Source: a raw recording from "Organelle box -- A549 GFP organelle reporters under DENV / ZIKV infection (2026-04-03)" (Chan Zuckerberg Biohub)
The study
Live A549 human lung adenocarcinoma cells, each well carrying one GFP-tagged organelle marker, were filmed in 3D every 6 h on a spinning-disk confocal, uninfected (two replicate wells) or infected with dengue or Zika virus. The collection allows organelle markers to be compared between these conditions.

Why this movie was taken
It is one of 17 uninfected control fields for this marker, from well B6; nobody chose it for what it shows. Left panel: GFP-tagged MAP1LC3B, a marker for autophagosomes, as the archive's maximum projection, which may not span the full cell depth; gamma 0.7, fixed contrast, and the brightest parts can saturate. Right panel: label-free phase of the same field, one plane, reconstructed from brightfield. Scale 0.352 µm per pixel. There are only 4 frames, at 0, 6, 12 and 18 h after the first; cells can move, divide or detach unseen between them. Filming began a few hours after virus was added to the infected wells; no virus is stated for this one. Bleaching, drift and focus are uncorrected. Fields of one well may overlap and are not independent replicates.

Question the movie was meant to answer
Without virus, how do the MAP1LC3B signal and the cells' number, shape and position look over 18 h, and does anything change, as a baseline for the infected wells?

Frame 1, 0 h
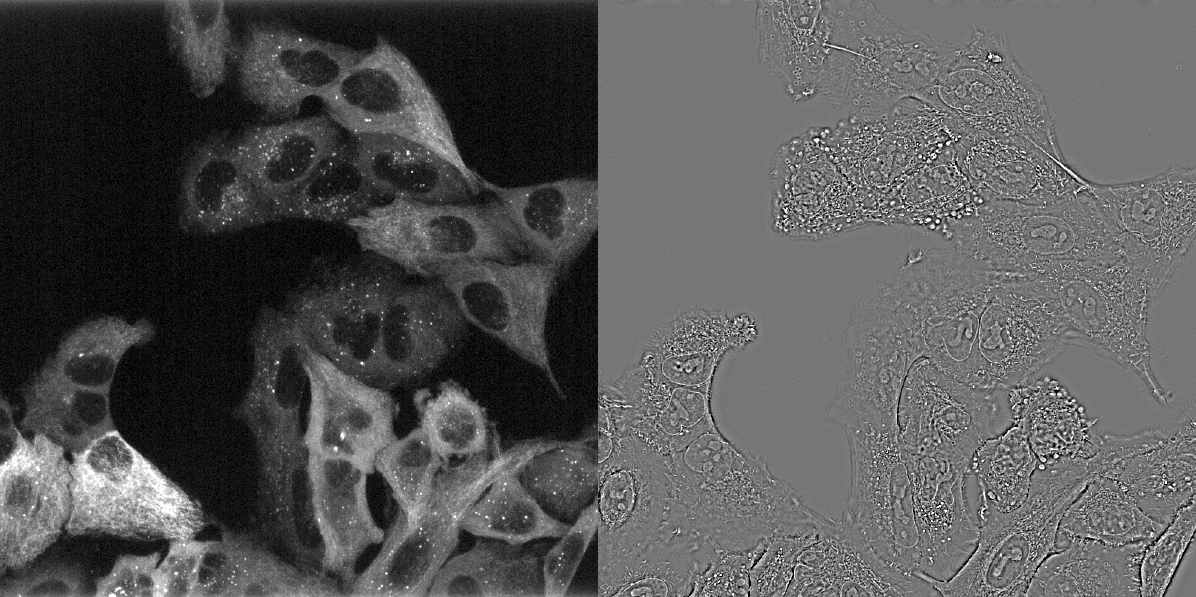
These A549 lung carcinoma cells carry GFP-tagged LC3B, which reports autophagy, the route by which cells enclose cytoplasm in membrane and deliver it to lysosomes. From other work, unlipidated LC3B is spread through the cytoplasm, while LC3B coupled to phosphatidylethanolamine sits on autophagosome membranes and appears as puncta. Dengue and Zika viruses are known to engage this pathway, so these uninfected cells show how much the marker and the cells vary on their own.

At the start most LC3B is diffuse in the cytoplasm and largely excluded from the nuclei, with small puncta in many cells, consistent with basal autophagy. Puncta number alone cannot separate faster formation from slower clearance, and some puncta could be aggregates. Cells differ widely: dim ones have distinct puncta, whereas the brightest, at lower left, shows a fibrous network that also crosses over its nucleus. This is probably LC3B bound along microtubules, as its name implies, made obvious by high expression.

The cells are spread and subconfluent, joined in islands beside open substrate they could migrate or divide into. Phase shows some heavily granular cells, including a puncta-rich upper group with refractile droplets or vesicles at its margins, and a compact, rough-edged cell lower down that may be stressed or weakly attached.

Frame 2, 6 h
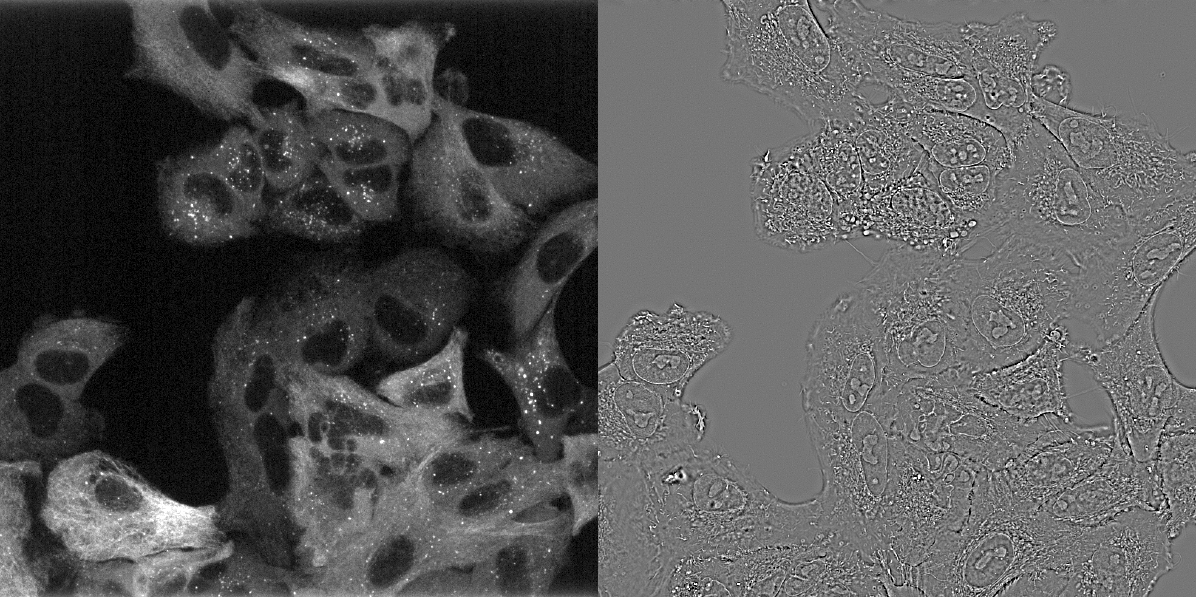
Over these 6 h the uninfected cells keep autophagy near its basal pattern while moving, reshaping and probably dividing. LC3B stays mostly diffuse and outside the nuclei. The granular upper group, however, has brighter puncta and about a third more bright ones per area, suggesting local accumulation of autophagosomes through faster formation or slower clearance, although changes in cell thickness or focus could contribute. About six nuclei now crowd that group where four were clear before. At its right side one large nucleus has given way to two smaller parallel ones with puncta clustered on their outer faces, a mirror arrangement that favours an unseen division over inward migration.

The brightest cell keeps its filamentous LC3B, favouring a stable microtubule-like association. It has narrowed on one side and drawn away from its bright, fibrous neighbour, though thin, dim cytoplasm still lies between them. Much of the leftward shift is shared across islands and is probably drift; the altered contacts are real rearrangement.

The compact, rough-edged cell has probably respread: a granular, angular cell of similar LC3B brightness now lies near its place. Two adjoining cells below it have clusters of LC3B-free compartments. Phase shows rounded outlines with nucleolus-like bodies there, and both cells already had lobed nuclei at 0 h, so fragmented nuclei are more likely than vacuoles and can occur without virus.

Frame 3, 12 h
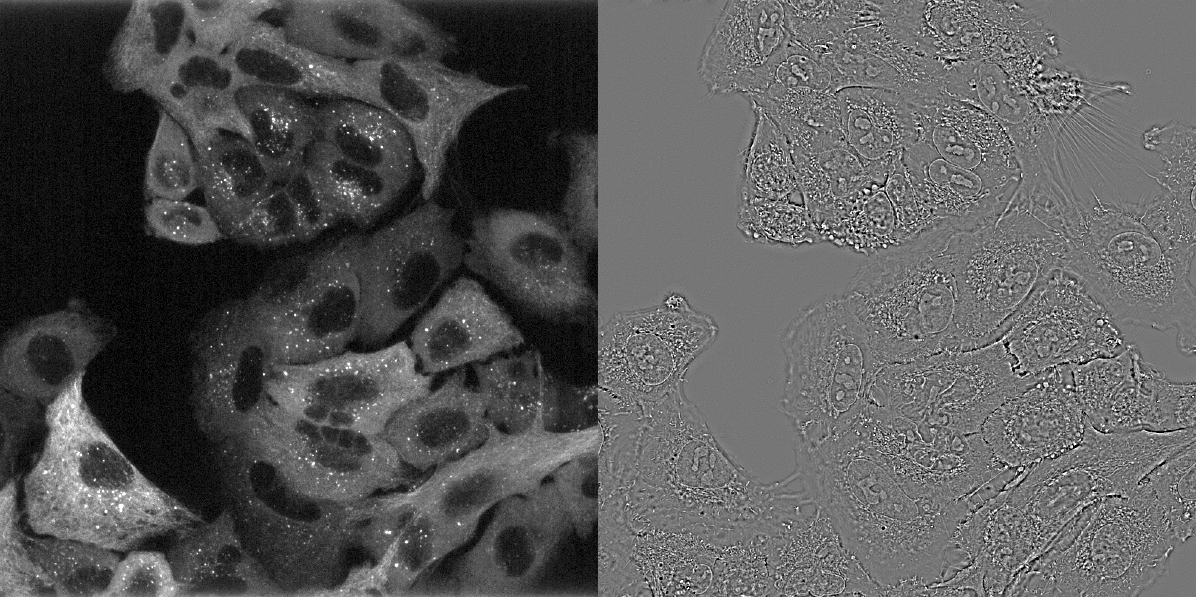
Autophagic structures become more prominent in several uninfected cells over this interval, while the islands keep remodelling. The brightest cell has stretched into a triangle, and larger puncta now cluster beside its nucleus, roughly twice as many bright ones as at 6 h. Its diffuse and fibrous LC3B is somewhat dimmer, but fine filaments remain. Autophagosomes have probably gathered near the cell centre, without evidence that LC3B left the microtubule-like network to make them; spreading or focus could also dim it. Dim cells bordering the gap also show more puncta, so the increase is no longer confined to the upper group; flux remains unknown.

The upper island has pulled away from its right-hand neighbours, leaving a fan of thin strands in phase that are probably retraction fibres still anchored to the substrate. Two small, compact cells at its left edge could be recent daughters, but no division was caught. The mirror pair of nuclei on the island's right has enlarged, with puncta still on the outer faces and no clear border between them, so these may be regrowing daughters or one binucleate cell.

The LC3B-free compartments persist in rows between two larger nuclei. Phase again shows bounded, nucleolus-like bodies there, so nuclear fragments or micronuclei remain the better reading, and the affected cytoplasm stays spread and attached.

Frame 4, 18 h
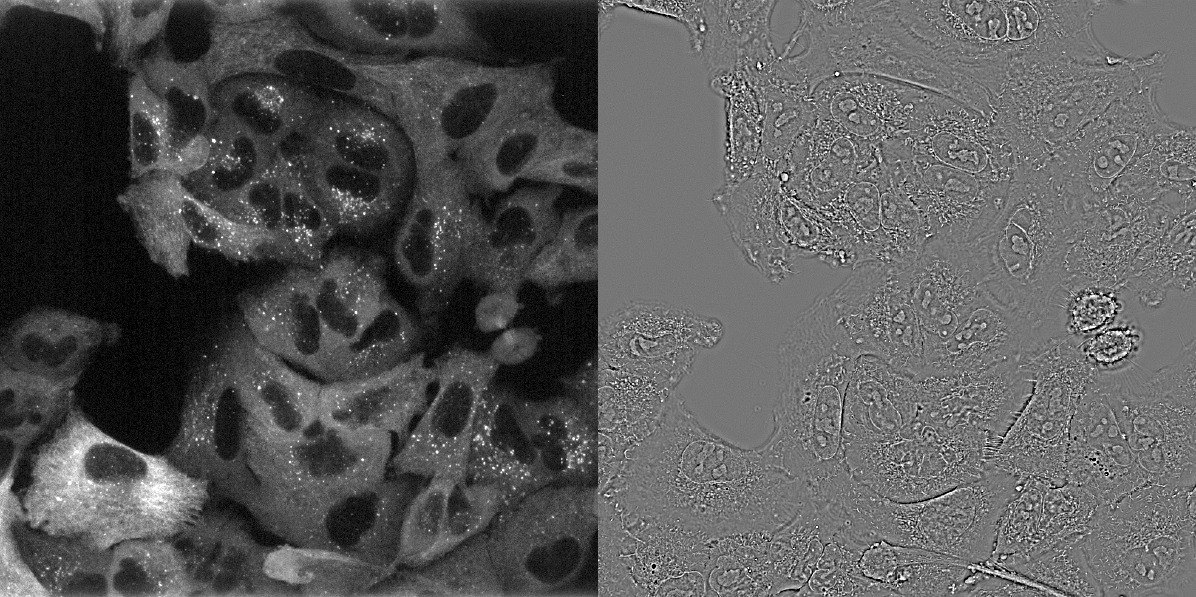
The uninfected population is still proliferating and closing gaps. Beside the central island, two small, rounded cells of equal size touch each other, most likely daughters completing division, although mitosis itself fell between frames and paired dying cells are not excluded. LC3B is diffuse throughout them, with a brighter patch facing the contact in each and almost no puncta, which fits the known fall in autophagosome number during mitosis (PMC7138195). Spread cells now occupy the space where the upper island had left retraction fibres, so that separation was temporary. A compact group with three nuclei replaces two spread cells, through division or migration. At the lower edge a rounded, LC3B-bright cell trails a long process and may be dividing or loosening its hold.

Puncta remain abundant around nuclei in the upper group and in some cells to the right, but sparse elsewhere, so autophagosome load varies by cell rather than rising uniformly. The brightest cell has lost most of its large puncta, so the 12 h cluster was transient, through clearance, dispersal or focus. Its LC3B now forms radial streaks at a ragged, spiky margin, while filaments inside are fine and no clearer than before.

The rows of LC3B-free compartments have largely gone, leaving a small body beside a lobed nucleus. Nuclear abnormality remains likely; fragments may have moved, overlapped or been shared out between cells.

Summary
Uninfected A549 cells run basal autophagy. Most LC3B waits in the cytoplasm, and some, once lipidated (known from other work), marks autophagosomes as puncta until lysosomes clear them. At 0 h LC3B was mainly diffuse and excluded from nuclei, with small puncta in many cells and a filamentous network in the brightest one. By 6 h the granular upper group held more and brighter puncta and more nuclei, including a mirror pair that suggests division. At 12 h puncta clustered beside nuclei there and rose in some neighbouring cells, while the upper island pulled away, leaving probable retraction fibres. By 18 h cells had filled that space, and a touching pair of rounded cells probably marked a recent division. Puncta stayed abundant in some cells and sparse in others. The brightest cell kept fine LC3B filaments throughout and gained a transient cluster of puncta at 12 h. Formation and clearance of autophagosomes cannot be separated here.

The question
This movie answers the question partly. Without virus, LC3B remained mostly diffuse in all four frames, but puncta increased in some cells, clearest in the upper group from 0 to 6 h and still present at 12 and 18 h. Cells stayed mostly spread and attached, changed shape and neighbours, and covered more of the field, from about 57% to 73%. Division probably contributed, but migration and drift across the field edges prevent a reliable growth rate. No widespread rounding or loss appeared, although single cells could have detached unseen. Three other uninfected fields also filled in. Bright puncta per cell area rose here by about 40% and in another field of this well, but not in two fields of the other uninfected well, so a rise is possible without virus but not general. One field of 17 cannot set the baseline: focus, thickness, bleaching and the projection affect puncta counts, and flux was not measured.

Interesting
1. Puncta-rich cells stay together in the upper group from 0 to 18 h, with puncta gathering around nuclei. A small puncta-rich group in another field of this well also persists. Related cells might inherit an autophagic state, or share a clearance defect or local stress. The pattern is fairly certain, its cause is not. Lineage tracking with bafilomycin and a lysosome marker would test this.

2. The brightest cell has about twice as many bright puncta at 12 h as at 6 h, and most are gone by 18 h, while its LC3B filaments persist. Autophagosomes may form and clear in a pulse on top of a steady microtubule-bound pool, though focus could explain part of it. Confidence is low to moderate. Imaging every few minutes with tubulin, nocodazole and a lipidation-deficient LC3B (G120A) would test it; because G120A can still form puncta when autophagy fails (PMC6625982), an aggregate marker such as p62 is needed too.

3. Nuclei look irregular without virus: two adjoining cells have lobed nuclei at 0 h and clustered LC3B-free compartments at 6 and 12 h, with matching outlines and nucleolus-like bodies in phase, and a lobed nucleus with a small body remains at 18 h. Paired nuclei in the upper group lack an obvious boundary between them at 12 and 18 h. Faulty division could produce micronuclei or binucleate cells. Confidence is moderate, because overlap and tight daughters remain possible. DNA and membrane dyes with imaging every few minutes would test it.

